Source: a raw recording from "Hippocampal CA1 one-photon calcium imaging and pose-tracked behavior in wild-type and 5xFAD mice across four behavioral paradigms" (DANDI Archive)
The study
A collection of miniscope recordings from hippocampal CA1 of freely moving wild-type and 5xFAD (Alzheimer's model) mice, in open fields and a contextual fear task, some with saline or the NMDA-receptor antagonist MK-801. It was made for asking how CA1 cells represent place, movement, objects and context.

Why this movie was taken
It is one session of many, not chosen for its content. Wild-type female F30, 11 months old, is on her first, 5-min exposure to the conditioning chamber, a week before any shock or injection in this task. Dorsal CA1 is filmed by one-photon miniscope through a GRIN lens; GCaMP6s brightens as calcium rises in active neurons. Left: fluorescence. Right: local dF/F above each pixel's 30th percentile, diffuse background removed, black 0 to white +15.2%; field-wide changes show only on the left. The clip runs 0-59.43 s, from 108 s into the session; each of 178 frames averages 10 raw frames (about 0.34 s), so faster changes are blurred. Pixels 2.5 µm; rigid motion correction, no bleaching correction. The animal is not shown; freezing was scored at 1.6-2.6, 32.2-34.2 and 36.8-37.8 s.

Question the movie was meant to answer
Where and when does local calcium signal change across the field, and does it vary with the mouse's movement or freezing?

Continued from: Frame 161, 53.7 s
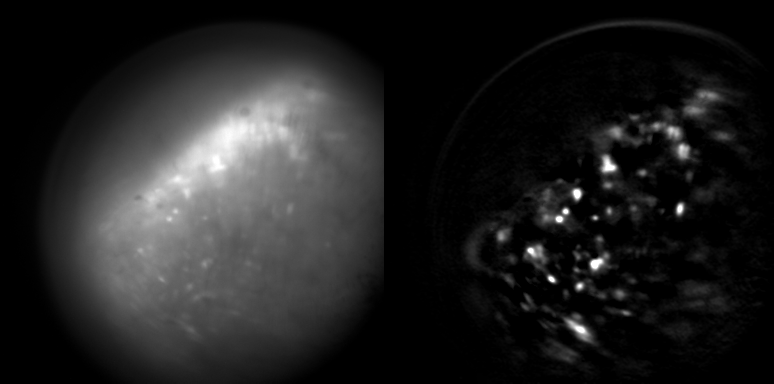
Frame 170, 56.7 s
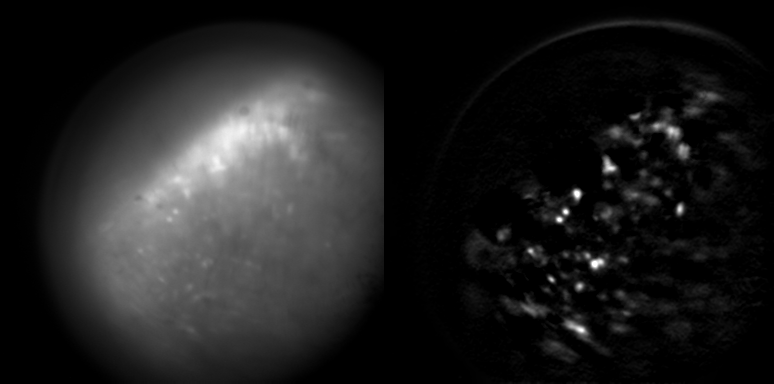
CA1 activity keeps thinning, and the few exceptions are mostly cells that were active a few seconds before. One of the compact cells just inside the band steps up again at about 54.1 s after sagging, and a small source above the lower cluster rises at about 54.4 s. The lobe beside the bright source near the lower cluster, which had weakened, strengthens again from 55.1 s. By 55.7 s it is intense, and it then resolves as a second spot. A renewed burst in an adjacent cell is the likeliest cause, which strengthens the earlier reading of two separate sources.

Elsewhere calcium is mostly clearing. The lens-margin pair dims progressively, and the small source toward the centre that had outlasted its neighbours is nearly gone by 55.7 s. The other compact cells just inside the band remain bright on the clipped display but fall steadily in raw fluorescence, as does the far-side narrow cell, so slow decay rather than continued firing best explains them.

No freezing is scored. The body-motion index keeps climbing, to 527 and then beyond, so the fading accompanies increasing movement, not rest. The lens-edge arc almost disappears by 54.7 s and returns at 56.4 s with grainy texture, so tissue shift may contribute to the late dimming and to the ring-like haze that appears near the centre at 56.1 s.

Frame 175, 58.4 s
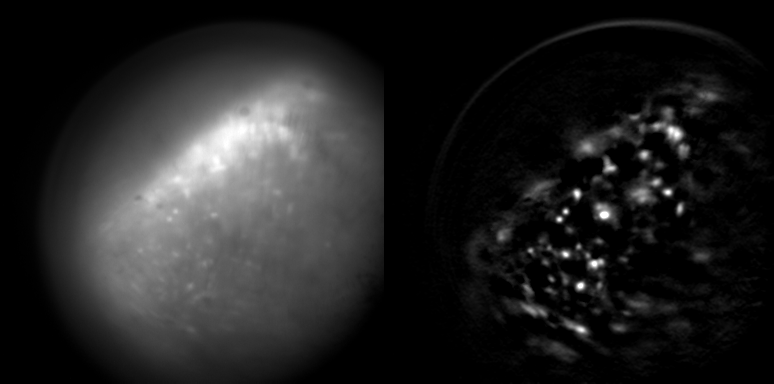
CA1 ends its thinning phase by recruiting another staggered group of cells, most strikingly one at the centre. Two compact sources toward the far end of the band switch on by 57.1 s; one persists while the other peaks near 57.4-57.8 s and then dims, as expected after a brief burst. A third appears beside them at 57.8 s and strengthens. The central cell then jumps to intense between 57.8 and 58.1 s and becomes distinct in raw fluorescence, suggesting a spike burst. Two cells around the bright lower pair also climb through 58.4 s, while that pair and the small cells just inside the band dim slightly.

The central cell emerges within the earlier ring-like haze, which persisted as the lens-edge arc faded. That weakens the tissue-shift explanation and makes low activity in neighbouring or out-of-focus cells more likely.

This recruitment begins in the most vigorous movement so far, with the body-motion index at 909 for 56-58 s. Running through new places or higher arousal could drive it, as calcium event rates in other recordings are higher during running than quiet wakefulness (PMC6435325). But the preceding fading also came with rising movement, so the link is only a coincidence in time. The arc returns from 57.8 s, leaving the diffuse patches along the band and the mesh-like lower-left texture uncertain.

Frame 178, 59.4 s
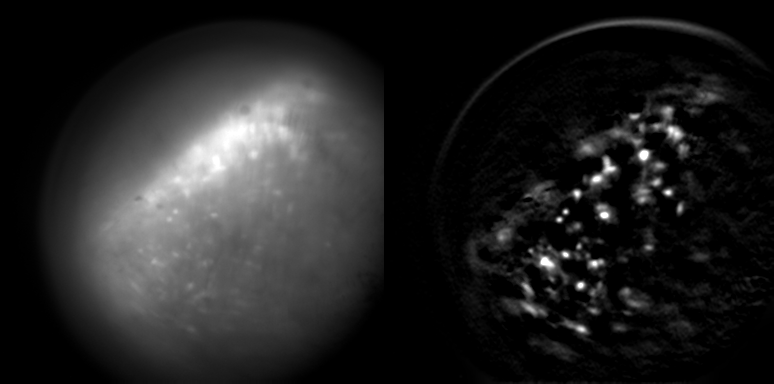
CA1 recruitment continues to the end of the clip, with three separated cells joining within about a second while the central cell holds most of its calcium signal. A small source just inside the band starts rising by 58.8 s and becomes compact by 59.1 s. Another near the band's far end, already moderately active, jumps at 59.1 s and is intense by 59.4 s. In parallel, a source between the lower pair and the lower-left streaks goes from faint to intense. The latter two also emerge in raw fluorescence, suggesting spike bursts; the lower source's wider halo may include a neighbour, processes or scattered light.

The lower pair dims, so activity is still being redistributed. The lens-edge arc strengthens from 59.1 s, leaving the streaks and diffuse patches uncertain, but this explains the distant compact rises less well.

No freezing is scored, and the body-motion index is still high (470). Across the clip, though, movement did not set the pace of recruitment: the densest onsets, near 10-12 and 44-51 s, came at low to moderate movement, activity thinned as movement rose at 52-56 s, and recruitment returned only at the peak. Turnover occurred mostly outside freezing, but three brief bouts and no position data cannot settle what drove it.

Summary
Dorsal CA1 neurons, mostly pyramidal, convert entorhinal and CA3 input into sparse firing, which GCaMP6s reports as calcium signals that outlast the spikes; here they typically took about five seconds to halve. The active cells formed a small, changing minority. At 0 s a ring of sources and one isolated cell dominated, then faded as single cells switched on. A larger group joined in sequence from 9.4 to 11.8 s and thinned by 14.1 s. Cells near the centre fired from about 15 s, several rose again together near 20.5 s, and they then decayed slowly as activity passed to cells near the densely labelled band by 31.9 s and to the lower-left streaks by 40.6 s. After a lull, one cell switched on at 44.3 s and recruitment built until about 51 s. Activity thinned until about 56 s, when another staggered group joined and kept growing to 59.4 s. The two largest recruitments came with field-wide rises in raw fluorescence of about 9% (8.4-11.8 s) and 15% (43.6-47.3 s), too large for lens displacement alone and probably neuropil and out-of-focus activity.

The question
The movie answers this partly. Where and when is fairly clear: local calcium rose in scattered, soma-sized sources, with dense recruitment at 9.4-11.8, 44.3-51.4 and 56.7-59.4 s, a smaller joint rise near 20.5 s, and thinning at 14.1, 41-43.6 and 52-56 s. The active sets at 0.0, 14.1, 40.6 and 49.4 s hardly overlapped (8% or less of their combined members); those at 49.4 and 59.4 s shared about two fifths. Onsets showed no overall relation to the body-motion index (rank correlation about 0). Recruitment peaked at low to moderate movement, activity thinned as movement rose at 52-56 s, and recruitment returned at the movement peak. Raw fluorescence had only a weak positive relation (0.4, not distinguishable from chance alignment), although the lowest raw signal came in the stillest stretch, 32-43 s; two other wild-type mice in the same chamber showed a stronger one (about 0.7). Freezing is unresolved: onsets near 1.6 s and 32 s began before their bouts, while a band-edge cell, a streak and an outer patch rose within the 36.8-37.8 s bout. Only six onsets fell in freezing, no fewer than chance placement would often give. Place cannot be tested without position.

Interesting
First, recruitment was staggered over seconds and accompanied by a brighter whole field. This could mean place-related sequences, or a shared shift in input or arousal. I am confident of both observations, but not their cause; extracted traces aligned to tracking and simultaneous field potentials would test it.

Second, some cells looked intense for about nine seconds, but unclipped raw fluorescence shows stepwise rises followed by slow decay, not a constant plateau. Repeated bursts followed by slow calcium clearance fit best. Decays were also slow in this mouse's open-field session and shorter in three other wild-type mice, which may reflect sensor level and calcium buffering. Spike recordings or a faster sensor would separate slow clearance from low-rate firing.

Third, the brain moved up to about 5 µm relative to the lens at the start of several recruitment periods (9.1, 44.3 and 58-59 s) and in the opposite direction near 20 s. After registration the tissue stayed within about 0.6 µm over most of the field, slightly more among the streaks, so in-plane motion cannot create the bright compact onsets. A change of posture might accompany both, or refocusing might alter which cells are visible. Accelerometry and a calcium-independent reference fluorophore could separate these.

